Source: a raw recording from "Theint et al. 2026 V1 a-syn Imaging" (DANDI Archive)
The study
Lewy body dementias involve alpha-synuclein aggregates in cortical neurons and impaired visual perception. Thy1-jRGECO1a mice received V1 injections of alpha-synuclein pre-formed fibrils, which seed aggregates, or a control solution, and were imaged awake through a cranial window over the following months to ask how this pathology affects spontaneous and visually evoked activity.

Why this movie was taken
It is one of many recordings in the collection, not chosen for its content. Mouse 284, awake and head-fixed before a black screen, was filmed 3 months after injection; the file does not say which injection. No stimulus is listed. The plane is in upper-layer V1. jRGECO1a, a red calcium indicator, brightens in neurons and their processes when they fire; aggregates are not reported. Left: fluorescence, fixed contrast. Right: same field, dF/F above each pixel's 30th percentile in this clip, black 0% to white +115%; faint flickering grain is photon noise. Pixels 1.1 µm. 150 frames, 0 to 59.6 s, each averaging 4 raw frames taken at 10 Hz (0.4 s per frame), so faster events are blurred. The clip is 600 of 3000 raw frames. Frames were rigidly aligned, smoothed and cropped; motion in depth and bleaching are uncorrected. The view may be rotated or mirrored.

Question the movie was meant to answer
Which cells or processes in this field are spontaneously active, how often, how strongly, and are they active together or separately?

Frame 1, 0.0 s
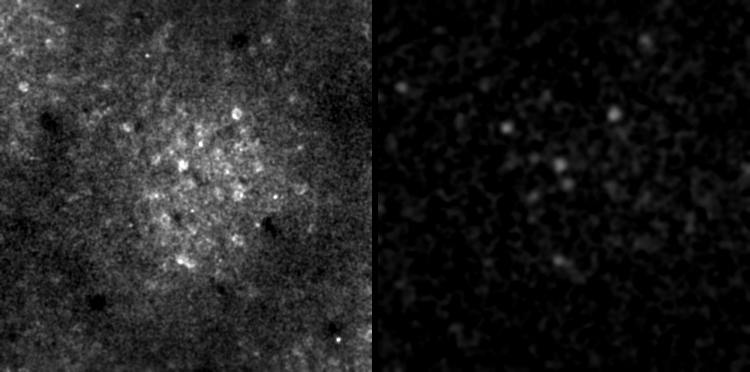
The tissue is upper-layer V1 of an awake mouse, where mostly excitatory pyramidal neurons, the cells Thy1 lines typically label, sit in a mesh of dendrites and axons. When such a neuron spikes, voltage-gated channels admit calcium, which binds jRGECO1a and brightens it; pumps and buffers then clear the calcium over hundreds of milliseconds. Several cell bodies appear as small rings because the indicator largely stays out of the nucleus, and the haze between them is neuropil. Dark round gaps are probably blood vessels, which carry no indicator. Some tiny, steady-looking bright specks could be indicator trapped in lysosomes, known for jRGECO1a, and need not mean firing.

With a black screen and no listed stimulus, activity should reflect recurrent cortical drive and behavioural state. The study asks whether seeded alpha-synuclein alters this, but this mouse's injection is unknown and aggregates are invisible.

At the start, firing is sparse. Roughly half a dozen scattered, soma-sized spots stand moderately above their own baselines, among them two cells at the upper edge of the dense central cluster and a close pair within it, while most labelled cells and the neuropil stay near baseline. These transients overlap, but one frame cannot show whether they began together.

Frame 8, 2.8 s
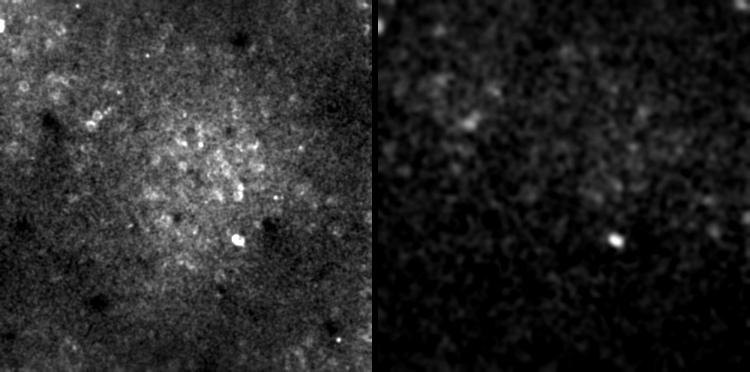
One neuron at the lower right edge of the central cluster now dominates, probably through a burst of spikes. It is barely above baseline at 1.6 s, jumps to the top of the dF/F scale by 2.0 s, and is still there at 2.8 s. A rise within about one frame fits rapid calcium entry; the persistence suggests repeated spiking, because in anaesthetised Thy1-jRGECO1a mice the signal halves within about 0.1–0.2 s after a response [PMC6181368].

Activity elsewhere is weaker and staggered. Most opening spots fade within a second, although one upper-edge cell brightens again at 0.8 s. A cell on the cluster's right side brightens at 0.4 s and again, modestly, beside the burst at 2.0–2.4 s. By 1.6 s the field is nearly quiet, so these cells are not continuously active.

At 2.8 s two adjacent ring-shaped somata up and left of the cluster brighten clearly, while the beaded process touching them shows no clear rise of its own. Neuropil gains 6–10% across the upper part of the field and falls slightly at the bottom. Such a regional rise fits shared local input, though a tilt or small depth shift is possible.

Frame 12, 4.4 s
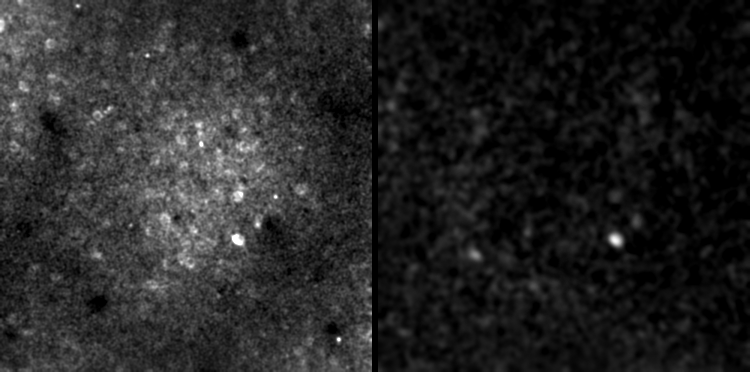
The neuron at the cluster's lower right edge fires in separate bouts rather than one long burst. Its calcium signal falls to about a third by 3.2 s, is low at 3.6 s, returns to the top of the scale at 4.0 s and is still strong at 4.4 s. That implies renewed spiking after a pause of under a second. The fast fall needs no special explanation, since half-decay averages only 0.11–0.18 s in anaesthetised Thy1-jRGECO1a mice [PMC6181368]; the upper-field neuropil rise ends in the same step.

The right-side cluster neuron brightens at 3.6 s, strengthens slightly at 4.0 s and mostly fades by 4.4 s. Its onset leads the second bout, so the two overlap without starting together. Other activity is brief: one of the two rings beside the beaded process at 3.6 s, a close pair at the cluster's upper right at 4.0 s, and a weaker cell below and left at 4.4 s. With only a slight neuropil change, this looks like staggered, sparse firing rather than a population event.

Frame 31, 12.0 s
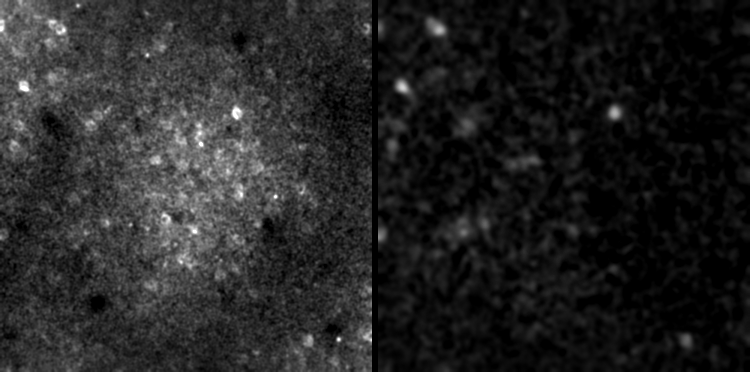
Firing passes between neurons as short, separate discharges. At 4.8 s a neuron beside a dark, probably vascular gap, next to the lower-right-edge burster, climbs to about +100% within one frame and is nearly back by 5.2 s. The burster itself, faint at 5.6–6.0 s, returns to the top of the scale at 6.4 s, halves by 6.8 s and is gone by 7.2 s. This is a third bout, not a lingering residue of the earlier ones. Several scattered cells rise moderately at 6.0–6.8 s, and a lower-cluster neuron at 7.6–8.0 s.

After mostly weak activity, a neuron near the lower-right corner jumps to the top of the scale at 10.8 s, and the soma left of the lower cluster rises weakly in the same frame. The corner neuron halves at once but stays raised by about 40% to 12.0 s, probably through a few added spikes. An upper-left soma builds from 10.8 s and holds strong through 12.0 s, when another upper-left soma and an upper-edge cluster neuron join it. Their staggered onsets fit separate firing, with shared input possible.

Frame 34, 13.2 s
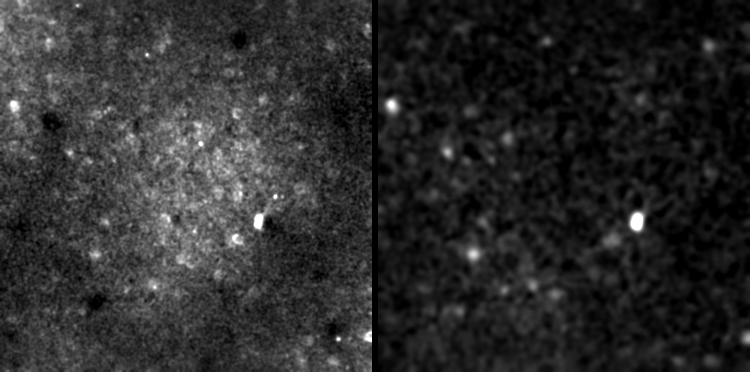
Two co-activations follow each other, the second led by a strong burst from the neuron beside the probable vessel. At 12.4 s the soma left of the lower cluster reaches the top of the scale. In the same frame the lower-right-corner neuron, about 260 µm away, fires again, with a soma at the right edge of the field and a weaker cell below and right of the cluster. All decline at 12.8 s. The common onset suggests brief shared drive, while the first cell still keeps over a third of its signal at 13.2 s.

At 13.2 s the vessel-side neuron goes from weakly raised to the display ceiling within one frame, probably through several closely spaced spikes. A far-left soma, another below the 12.4 s cell and a third to the left of the cluster rise strongly with it, and the right-edge soma brightens again. Neuropil gains about 8%, more toward the lower left, as expected of common input. The pattern of silent rings is unusual in this frame, so a small depth shift may add to weaker spots, but hardly makes the strong ones.

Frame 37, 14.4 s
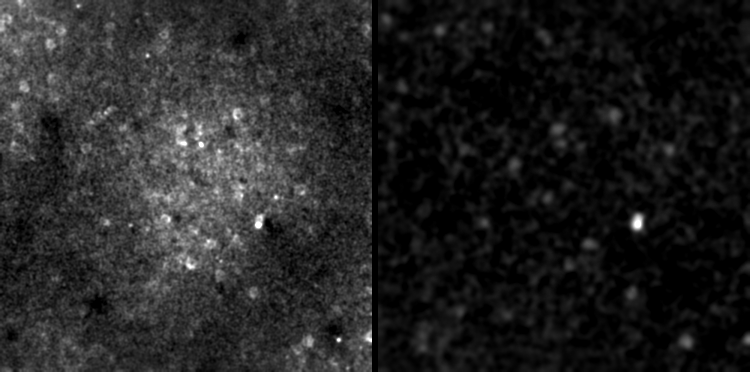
The vessel-side neuron keeps its calcium high for over a second, probably by spiking repeatedly. It stays at the display ceiling through 14.0 s, and its soma dims only at 14.4 s while dF/F remains close to the ceiling. Because the display saturates, some decline could have begun unseen.

Other cells share parts of this period. The far-left soma halves by 13.6 s but partly recovers at 14.0 s, while the one below the soma left of the lower cluster loses most of its signal. The ring-shaped burster just below and left of the vessel-side cell stays moderately raised at 13.6 s, then fades.

At 14.0 s the lower-right-corner neuron and the cell below and right of the cluster jump up, the right-edge soma peaks, and the soma left of the lower cluster rises modestly. These are the four that rose together at 12.4 s. Neuropil is again about 8% above its usual level, among the highest values so far, and nearly normal by 14.4 s as these cells dim. Repeated recruitment of the same distant cells favours shared input over chance, around one neuron that keeps firing longer.

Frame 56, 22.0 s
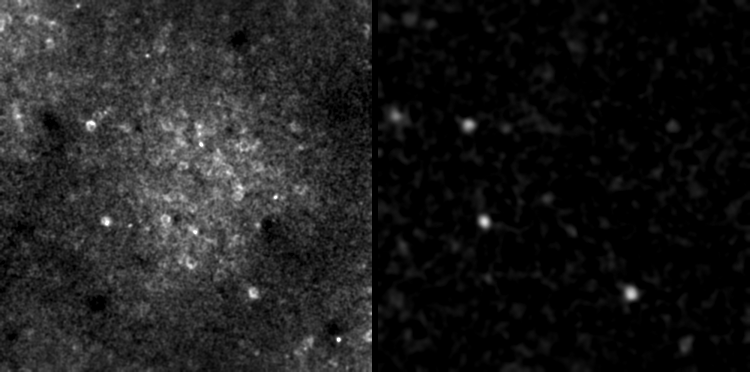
Familiar neurons keep returning in separate bursts. The vessel-side neuron falls close to baseline by 15.2 s, fires strongly at 16.0–16.4 s, recovers, and fires again at 20.4–21.2 s. Its ring-shaped neighbour, the lower-right-edge burster, fires at 18.8–19.2 s while the vessel-side cell is quiet, so the two spike independently.

Other cells fire mostly once or twice. An upper-cluster neuron is strong at 14.8 s, a soma at the upper edge of the field at 15.6 s and moderately at 17.2 s, one near the lower-left corner at 15.6 and 16.8 s, a lower-cluster neuron at 19.6 s and a left-side soma at 20.0 s.

At 21.2–21.6 s the right-edge soma, the lower-right-corner neuron, the soma left of the lower cluster and the cell below and right of the cluster all become active within two frames. This is the set that rose at 12.4 and 14.0 s, so recurrent shared drive is more likely than chance. By 22.0 s the corner neuron has faded, two partners remain bright, and one of the rings beside the beaded process has joined late; the process itself shows no clear rise.

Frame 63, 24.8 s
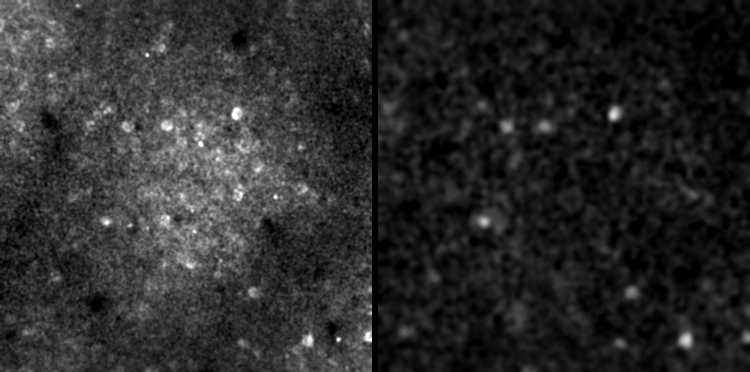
Two distant neurons now rise and fall almost in step. The soma left of the lower cluster fades to a low signal by 22.8 s, then returns at 23.6–24.0 s, dips to about half at 24.4 s and recovers by 24.8 s. The lower-right-corner neuron, some 260 µm away, follows the same course, dip included. Matching rises and dips suggest shared input driving repeated short discharges. Silent neighbours show no comparable swings, so depth motion alone is an unlikely cause. The cell below and right of the cluster joins moderately from 24.4 s and the right-edge soma at 24.8 s; the ring beside the beaded process, still bright at 22.4 s, does not return.

Other cells keep their own schedules. An upper-cluster neuron fires at 22.4 s, fades by 23.2 s and brightens again at 24.8 s. The ring-shaped burster at the cluster's lower right fires at 23.2 s and is gone by 24.0 s, while its vessel-side neighbour is silent.

At 24.8 s two more upper-cluster somata rise moderately and neuropil gains about 7% across the field, consistent with a broader wave of shared input.

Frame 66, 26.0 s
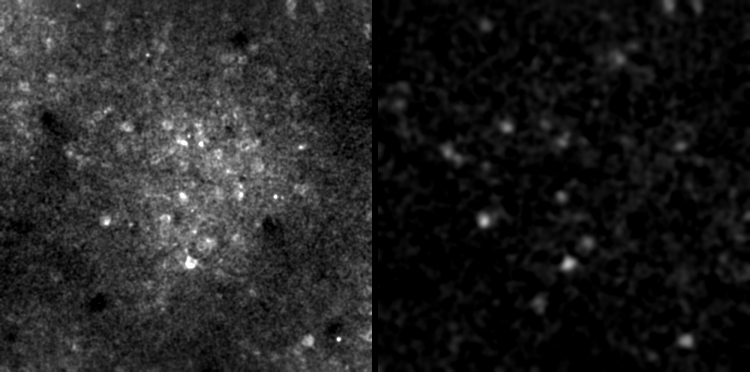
The distant co-active group reaches its strongest shared activity yet. At 25.2 s the soma left of the lower cluster, the lower-right-corner neuron and the right-edge soma are all near the top of the scale, with the cell below and right of the cluster moderately raised. They stay together for about a second, probably through repeated spiking, and all decline by 26.0 s. Neuropil is also high at 25.2 s. Silent structures look slightly different in these frames, so a small depth shift may contribute, but fixed bright specks hardly change.

A ring-shaped soma at the upper left of the cluster strengthens at 25.2–25.6 s and is still moderate at 26.0 s. It lies about 45 µm from the ring that was active beside the beaded process at 22.0 s, so this is a different partner rather than a repeated pairing. The upper-cluster neuron drops out by 25.2 s, and an adjacent soma brightens at 25.6 s.

At 26.0 s a lower-cluster neuron brightens within one frame and a soma to the left of the cluster begins to rise, as neuropil falls back. Firing thus passes from one set to other cells.

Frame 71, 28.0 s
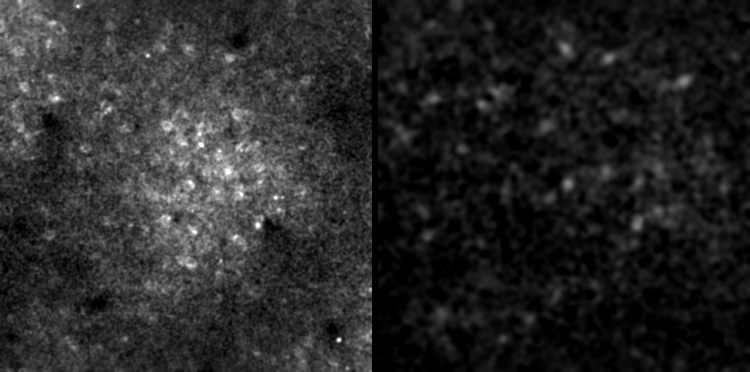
The vessel-side neuron bursts again with its ring-shaped neighbour and a familiar set of left-side cells. Both neighbours brighten at 26.4 s; the vessel-side neuron holds the display ceiling at 26.8–27.2 s and declines to about half scale by 28.0 s. The ring-shaped cell peaks at 26.8 s and collapses by 27.2 s, so the two share an onset but not a spike train.

Three left-side somata fire with them at 26.4–26.8 s: the far-left one, one below the soma left of the lower cluster, and one to the left of the cluster that peaks at the first frame. The same three rose with this neuron at 13.2 s, which strengthens the case for shared recurrent input. As the vessel-side burst continues they fade, so only its start is common.

Two adjacent lower-cluster neurons take turns, one at 27.2 s and the other, last seen at 26.0 s, at 27.6 s. At 28.0 s several scattered, mostly upper, cells rise moderately while neuropil gains 5–8% in the upper field. Weak regional recruitment is plausible, though refocusing could add to it.

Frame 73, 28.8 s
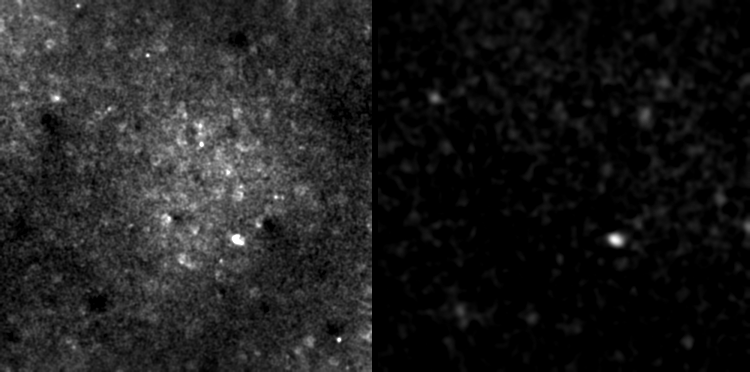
The ring-shaped burster at the cluster's lower right, the same cell whose bouts dominated the opening seconds, fires again, now almost alone. It is near baseline at 28.0 s, strong at 28.4 s and close to the top of the dF/F scale at 28.8 s. Fast onset followed by a further rise suggests several spikes whose calcium adds up before pumps can clear it. Its vessel-side neighbour goes on fading to a low signal, although the two started together at 26.4 s, so their coupling is at most occasional.

The scattered spots of 28.0 s mostly fade over the next frames. A soma well below the cluster and a faint group toward the lower left brighten moderately at 28.4 s, then largely fade, consistent with brief discharges.

By 28.8 s the neuropil signal has dropped from above to slightly below its usual level, mainly in the lower part of the field, while silent rings are merely back at their average brightness. That looks more like the end of a weak regional rise than a depth shift, although blood volume or slight movement could also contribute.

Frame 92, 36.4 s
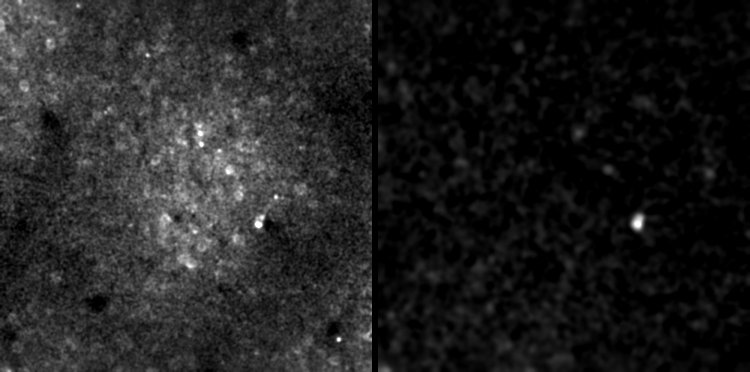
The neuron beside the probable vessel enters its longest active period so far, probably through repeated bursts. From 29.2 to 36.4 s it is raised in every frame, at +90% or more in 15 of 19. Its signal sags only at 31.2 s and at 33.6–34.4 s, and each time climbs back to the ceiling within one frame. Calcium from one burst should not last this long or rise again, so spiking must be renewed many times.

Its ring-shaped neighbour keeps its own schedule: weak at 29.2–30.0 s, quiet by 30.4 s, at the top of the scale at 32.8–33.2 s and mostly faded by 34.0 s. A mid-cluster neuron fires strongly at 29.2 s and again at 32.8 s, and a soma well below the cluster is active at 29.2–30.0 s. Both rises of the mid-cluster cell fall within the vessel-side period, so brief shared drive is possible. Other cells, such as one near the lower left at 33.6 s, fire alone. By 35.2 s the vessel-side neuron fires almost by itself, so any sharing is transient.

A diffuse neuropil rise at 31.2 s comes without strong somatic recruitment and could reflect input, blood volume or movement.

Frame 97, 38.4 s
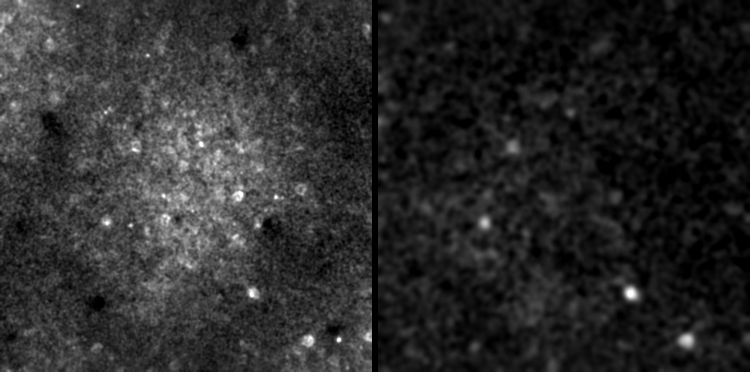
The long active period of the vessel-side neuron ends, and the distant co-active group returns. The vessel-side signal is high through 37.2 s, falls at 37.6 s and is low by 38.0 s, consistent with clearance once spiking stops. The ring-shaped neighbour jumps up just as it declines, at 37.6 s, then fades by 38.4 s. That overlap is mostly one cell's decay, so it need not mean synchronous firing. A soma well below the cluster also peaks at 37.6 s, after a weaker rise at 36.8 s.

At 38.4 s four separated neurons rise from near baseline within one frame: the cell below and right of the cluster to the top of the scale, the lower-right-corner neuron and the soma left of the lower cluster strongly, and a ring up and left within the cluster's edge moderately. The first three also rose together at 12.4, 14.0 and 21.6 s and were active at 24.8–25.6 s, which points to recurring shared input. The fourth is a new partner, not the soma beside the beaded process. Neuropil rises about 7%, most in the lower left. A depth shift may add to weaker rises, but hardly explains these.

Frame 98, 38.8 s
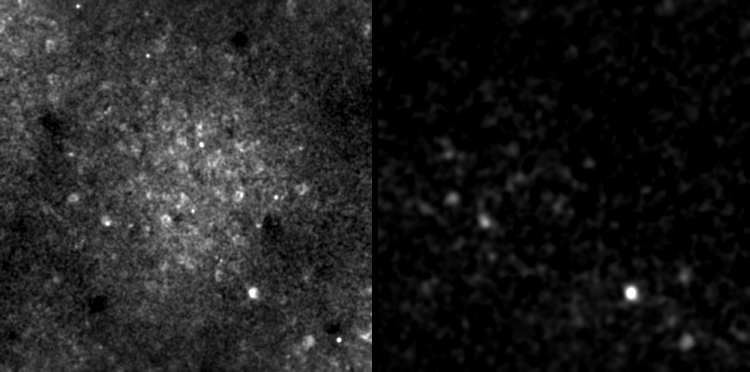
The four neurons that brightened together at 38.4 s now separate, so any shared drive was brief and each cell's own spiking sets how long its signal lasts. The neuron below and right of the cluster stays at the top of the dF/F scale, and its soma brightens further, so it probably keeps spiking. The cell left of the lower cluster dims only slightly, which suggests a few added spikes, since jRGECO1a should otherwise lose much of its signal in 0.4 s. The lower-right-corner neuron loses nearly half, as expected after a short discharge.

The ring up and left in the cluster drops back close to baseline, while two somata further left brighten moderately. This could be one cell falling silent as others fire. However, neuropil falls by about 9% in the same step and silent rings match their usual pattern poorly, so a small depth shift may exaggerate both changes. It hardly explains the sustained strong burst.

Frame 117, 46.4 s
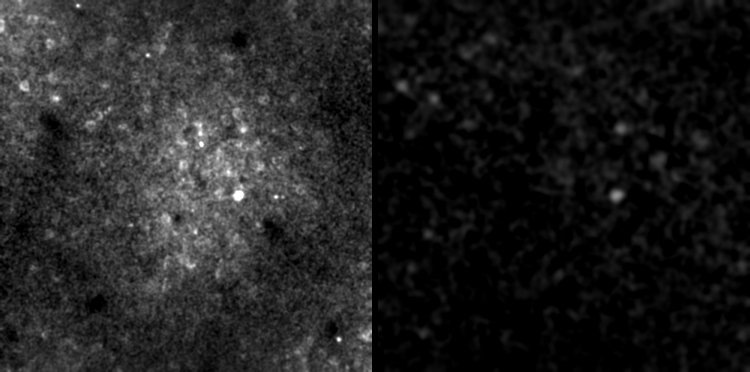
Firing alternates between loose, scattered co-activation and near-silence, with mostly different cells each time. The neuron below and right of the cluster loses over half its signal by 39.2 s, when little else is active and neuropil is unusually low, rises slightly at 40.0 s and is gone by 40.8 s. At 40.0 s a far-left soma last strong at 20.0 s, several cluster neurons and a cell near the lower-right corner are active over a small neuropil rise, so brief shared input is possible.

After the quiet frame at 40.8 s, an upper-cluster neuron and a soma close beside the cell left of the lower cluster fire at 41.2 s. A lower-cluster neuron fires strongly at 42.0 s, and the soma beside the left cell again at 42.8 s, without that neighbour. The ring-shaped burster at the cluster's lower right fires at 44.0 s, holds for about a second and is near baseline by 45.2 s, while its vessel-side neighbour stays silent.

A ring-shaped neuron on the cluster's right side is moderately raised from 45.6 s and peaks at 46.4 s, with weaker cells above it and two upper-left somata. The brightest cell at this site at 40.0 s was its immediate neighbour, so adjacent neurons again fire separately.

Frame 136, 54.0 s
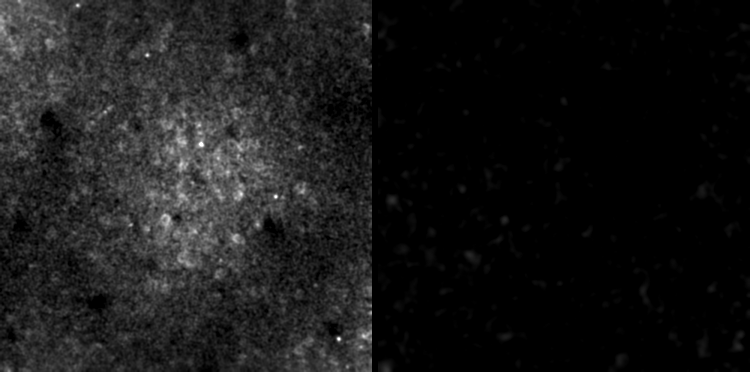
Firing stays sparse and keeps changing hands, then stops abruptly across the field at 54.0 s. The ring-shaped burster at the cluster's lower right fires at 47.2 s, and single cells follow: an upper-left soma at 48.4–49.2 s, a lower-cluster neuron at 48.8 s with a mid-left cluster cell, and again at 51.2 s with a soma at the lower right edge. At 50.4 s the cell left of the lower cluster fires without its distant partners, so the group is not obligatory.

Activity then grows. An upper-cluster neuron, a mid-cluster cell and a lower-left soma rise at 52.0 s; the immediate neighbour of the left cell fires strongly at 52.4 s without it, again arguing for separate spiking. The lower-left soma stays raised to 53.2 s, when the ring-shaped burster and two other cells join it.

By 54.0 s no soma stands out. Neuropil and silent rings dim together, by about 9–10%, and across the whole field. Proportional dimming of active and inactive structures suggests a blood-volume or movement effect on brightness, which could add to a real pause in firing; the somata active at 53.2 s fell further than that.

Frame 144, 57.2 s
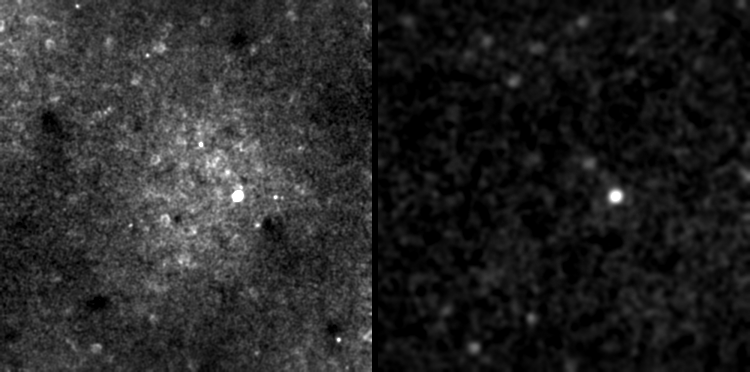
The field leaves its lull through single, brief discharges, then one neuron on the cluster's right side fires a strong burst. An upper-cluster cell and one near the upper edge brighten moderately at 54.4 s. At 55.2 s a soma beside the upper-left vascular gap takes over and is gone by 55.6 s, a fall that fits clearance after a short discharge.

At 56.4 s the vessel-side neuron, quiet since about 38 s apart from weak flickers, jumps to about +100% within one frame, halves by 56.8 s and is low by 57.2 s. The right-side neuron is near baseline at 56.0–56.4 s, strong at 56.8 s and at the top of the dF/F scale at 57.2 s, a further rise that suggests repeated spikes whose calcium adds up. Its burst begins as the vessel-side cell is already clearing, so the two fire in succession rather than together.

A mid-cluster neighbour and several left-side somata also rise modestly by 57.2 s, with about 4% more neuropil signal. Shared input is possible; a small depth shift could contribute to these weak rises but hardly explains the bursts.

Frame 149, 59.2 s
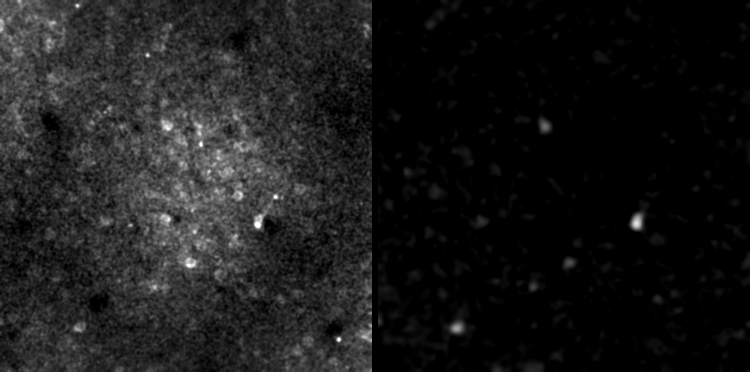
The right-side neuron's burst ends, the field goes briefly quiet, and the vessel-side neuron fires again. The right-side signal stays at the top of the dF/F scale through 57.6 s, then falls to about a quarter by 58.0 s, which fits jRGECO1a's fast clearance once spiking stops. A mid-cluster neighbour peaks moderately at 57.6 s and is mostly gone by 58.0 s, a brief overlap without a shared spike train. No soma stands out at 58.4 s.

At 58.8 s the vessel-side neuron jumps to about +90% and holds there at 59.2 s, suggesting repeated spikes. A cell below the cluster rises with it and soon dims. A lower-left soma builds over the two frames, and an upper-cluster soma joins at 59.2 s, so recruitment is staggered.

A thin process running from the vessel-side neuron toward a bright speck becomes clearer as the soma fires, although neuropil dims widely at 59.2 s. The same faint line was also clearer, on average, during this neuron's earlier active periods. Calcium entering one of its dendrites is therefore the likelier reading, with small shifts in depth a lesser possibility.

